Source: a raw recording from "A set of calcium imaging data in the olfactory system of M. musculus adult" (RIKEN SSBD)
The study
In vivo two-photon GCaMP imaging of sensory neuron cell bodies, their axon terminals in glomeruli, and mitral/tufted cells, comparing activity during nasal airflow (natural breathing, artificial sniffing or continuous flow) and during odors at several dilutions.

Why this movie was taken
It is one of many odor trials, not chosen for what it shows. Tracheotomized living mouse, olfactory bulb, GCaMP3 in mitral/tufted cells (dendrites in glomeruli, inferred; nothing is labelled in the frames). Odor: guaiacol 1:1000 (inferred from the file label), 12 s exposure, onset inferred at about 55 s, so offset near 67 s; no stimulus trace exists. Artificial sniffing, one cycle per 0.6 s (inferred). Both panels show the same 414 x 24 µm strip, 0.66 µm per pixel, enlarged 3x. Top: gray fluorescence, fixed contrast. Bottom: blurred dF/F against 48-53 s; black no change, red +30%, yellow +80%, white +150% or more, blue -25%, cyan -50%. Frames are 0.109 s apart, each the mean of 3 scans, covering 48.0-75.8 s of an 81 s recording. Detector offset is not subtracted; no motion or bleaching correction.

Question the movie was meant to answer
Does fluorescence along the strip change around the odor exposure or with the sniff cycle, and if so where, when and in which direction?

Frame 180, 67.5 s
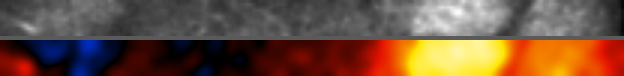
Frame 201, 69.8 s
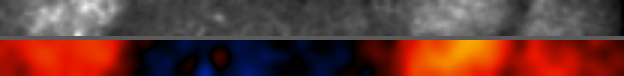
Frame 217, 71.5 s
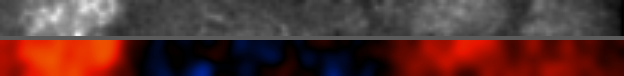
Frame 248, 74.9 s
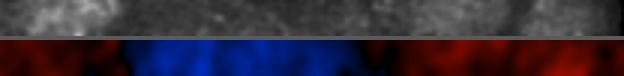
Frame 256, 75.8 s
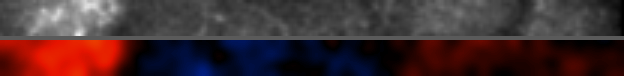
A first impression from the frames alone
Neighbouring glomeruli diverge after odor: one has an enlarged airflow beat, the other a reduced beat and a lasting low level. Seen: after 69 s the resting-bright patch swings about 30 points per sniff, nearly twice its earlier swing, with crests near 32-40%, and neither crest nor trough runs down over several seconds. The middle tufts beat in the same phase at about 40% less than before and stay 2-11% below their mean. The boundary between the two is sharp. Inference: a short odor exposure may leave an after-effect on airflow gain with opposite sign in different glomeruli. This matters because airflow drive is usually treated as a stable background for odor. Residual odor is less likely for the resting-bright patch, since the late signals run down while its beat does not, but a receptor with slow odor clearance is not excluded.

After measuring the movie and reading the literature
After odor, neighboring patches keep opposite sniff rhythms
In four of four guaiacol trials of one mouse olfactory bulb field, for about six seconds after the odor one patch pulsed 1.6 to 1.8 times as strongly with each artificial sniff as before the odor, while the region beside it pulsed only 0.5 to 0.7 times as strongly; the cause is untested.

The deciding tests cannot be run here: no blank trial, other odor, stopped flow, flow trace, axial stack or sensory-terminal movie was available. What follows is one field and one odor, 4 of 4 trials.

Mitral and tufted cells pulse with airflow even without odor. Here a bright patch and the region beside it beat nearly in phase at about 1.67 Hz, and guaiacol strongly excites both. At about 67 s both fall and their beats almost vanish. Then they part, in 4 of 4 trials: the bright patch sits 25-36% above baseline with a beat 1.61-1.80 times its earlier size, and the middle sits 7-23% below with 0.50-0.69. All six sub-regions agree in every trial. The sign flips at x 125-133. Pre-odor halves differ by at most 12%. The pre-odor bright beat is the same in every trial, so the state resets.

Processing is a poor explanation. Averaging three scans trims a 0.6 s beat by about 5% (calculated), equally before and after. Smoothing and the strip crop act alike on both windows. Signs survive without gamma inversion and with added offsets. Lateral shift is at most 0.55 display pixel and texture is kept in 4 of 4 trials. The excerpt ends at 75.8 s, so duration beyond six seconds is unknown.

Several measurements limit the claim. Divided by its own mean, the beat change shrinks to 1.28-1.34 and 0.64-0.75. Mean and beat move together, so one change in burst drive, or a calcium shift through a non-linear indicator, could give both. The bright beat slips slightly, and the middle recovers, in 4 of 4 trials. Right-hand glomeruli still beat near antiphase, so odor has not fully gone. Late phase cannot be proven airflow-like across 20 s.

For an after-effect: the bright patch drops below baseline and then climbs, stays level while the right-hand glomeruli lose about half their excess, and its odor-period phase is about 30 degrees ahead of its pre and post phases. A slowly clearing odor on a sensitive receptor still could raise the bright patch; it would not depress the middle.

Bulbar after-effects are known. PMC13066794 reports that odor responders tend to be suppressed afterward, and the middle fits. What remains new is the sniff-locked beat after odor, and a patch raised both during and after it. The probable source paper could not be read and may plot this field.

The divergence is seen and repeatable; airflow gain, and its cause, are untested.

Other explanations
1. Residual dilute odor driving a sensitive, slowly clearing receptor in the bright patch (about 0.3). For: odor-driven beats persist at right; bright amplitude slips slightly in 4 of 4 trials; a dilute odor could also have a late phase. Against: the mean is level while the right-hand glomeruli lose about half; the patch first fell below baseline and then rose, which simple clearance does not predict, though release from adaptation or inhibition with odor remaining could. It does not explain the middle's depression.
2. Indicator non-linearity acting on a tonic calcium shift (about 0.3 as contributor to the beat change; the mean would still show an after-effect). For: beat rises with mean in both regions; dividing by the mean leaves only 1.28-1.34 and 0.64-0.75. Against: no common curve fits both, but separate curves are not excluded.
3. Lasting airflow change when the valve switches (about 0.05 as sole cause). For: no flow trace; both beats collapse at offset. Against: opposite signs side by side.
4. Focus shift or drift (about 0.02). For: no axial stack. Against: lateral shift at most 0.55 display pixel (0.2 raw pixel), texture correlation 0.99 bright and 0.89-0.95 middle, 4 of 4 trials; crest-to-trough shift at most 0.2 display pixel; reset between trials.
5. Bleaching: cannot raise the bright patch and does not reset.
6. Averaging or display: see full report; cannot give opposite signs.

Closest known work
Nearest, PMC13066794 (opened): mouse mitral/tufted glomerular dendrites and locust projection neurons. Same: odor-specific activity outlasts offset, and ON responders tend to be suppressed afterward, as in the middle region. Differs: awake mice; the passages read treat population vectors, not the sniff-locked beat. What is left as new: the beat amplitude after odor, and one patch raised both during and after odor, contrary to the inversion trend. It cites Patterson et al. 2013 (odor afterimage in the bulb; not opened).
PMC13116878 (opened): resting glomerular activity is glomerulus-specific, partly airflow-driven and very stable; long isoamyl acetate gave a small change. Differs: no sniff-beat change after a short odor in the passages read.
PMC7378796 (opened): sniff-locking of sensory input and mitral/tufted cells; no post-odor gain change in the passages read.
PMC8059884 (opened): glutamate input shows adapting, facilitating and slow-return responses; a possible mechanism, not this effect.
PMC6397952 (abstract only): concentration-change coding. PMC3578271 (abstract only): juxtaglomerular offset responses.

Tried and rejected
- Motion: measured in 4 of 4 trials, including crest against trough; not the cause. Focus shift itself is not directly testable.
- Saturation: 0.05% of pixels.
- Gamma inversion: without it the ratios are 1.54-1.70 and 0.53-0.70. Black level: adding 0, 20 or 50 units leaves the mean-normalized ratios on opposite sides of 1 (1.28-1.48 and 0.56-0.75).
- Single-trial chance: same in 4 of 4.
- Absolute phase over 20 s as proof of airflow drive: fitted frequencies differ by a few thousandths of a hertz, enough to move phase by about 20 deg; not used.
- Right-hand glomeruli as proof that odor has gone: they still beat near antiphase, so no.
- Separating gain from tonic level: inconclusive.
- The pre-odor half/half ratio of the weakly beating r1 region is unstable (0.81-4.91), so its post/pre ratios are not used.
- Trial FOV2_1 differs in size: middle mean -22% against -7 to -13% in the others; cause unknown.

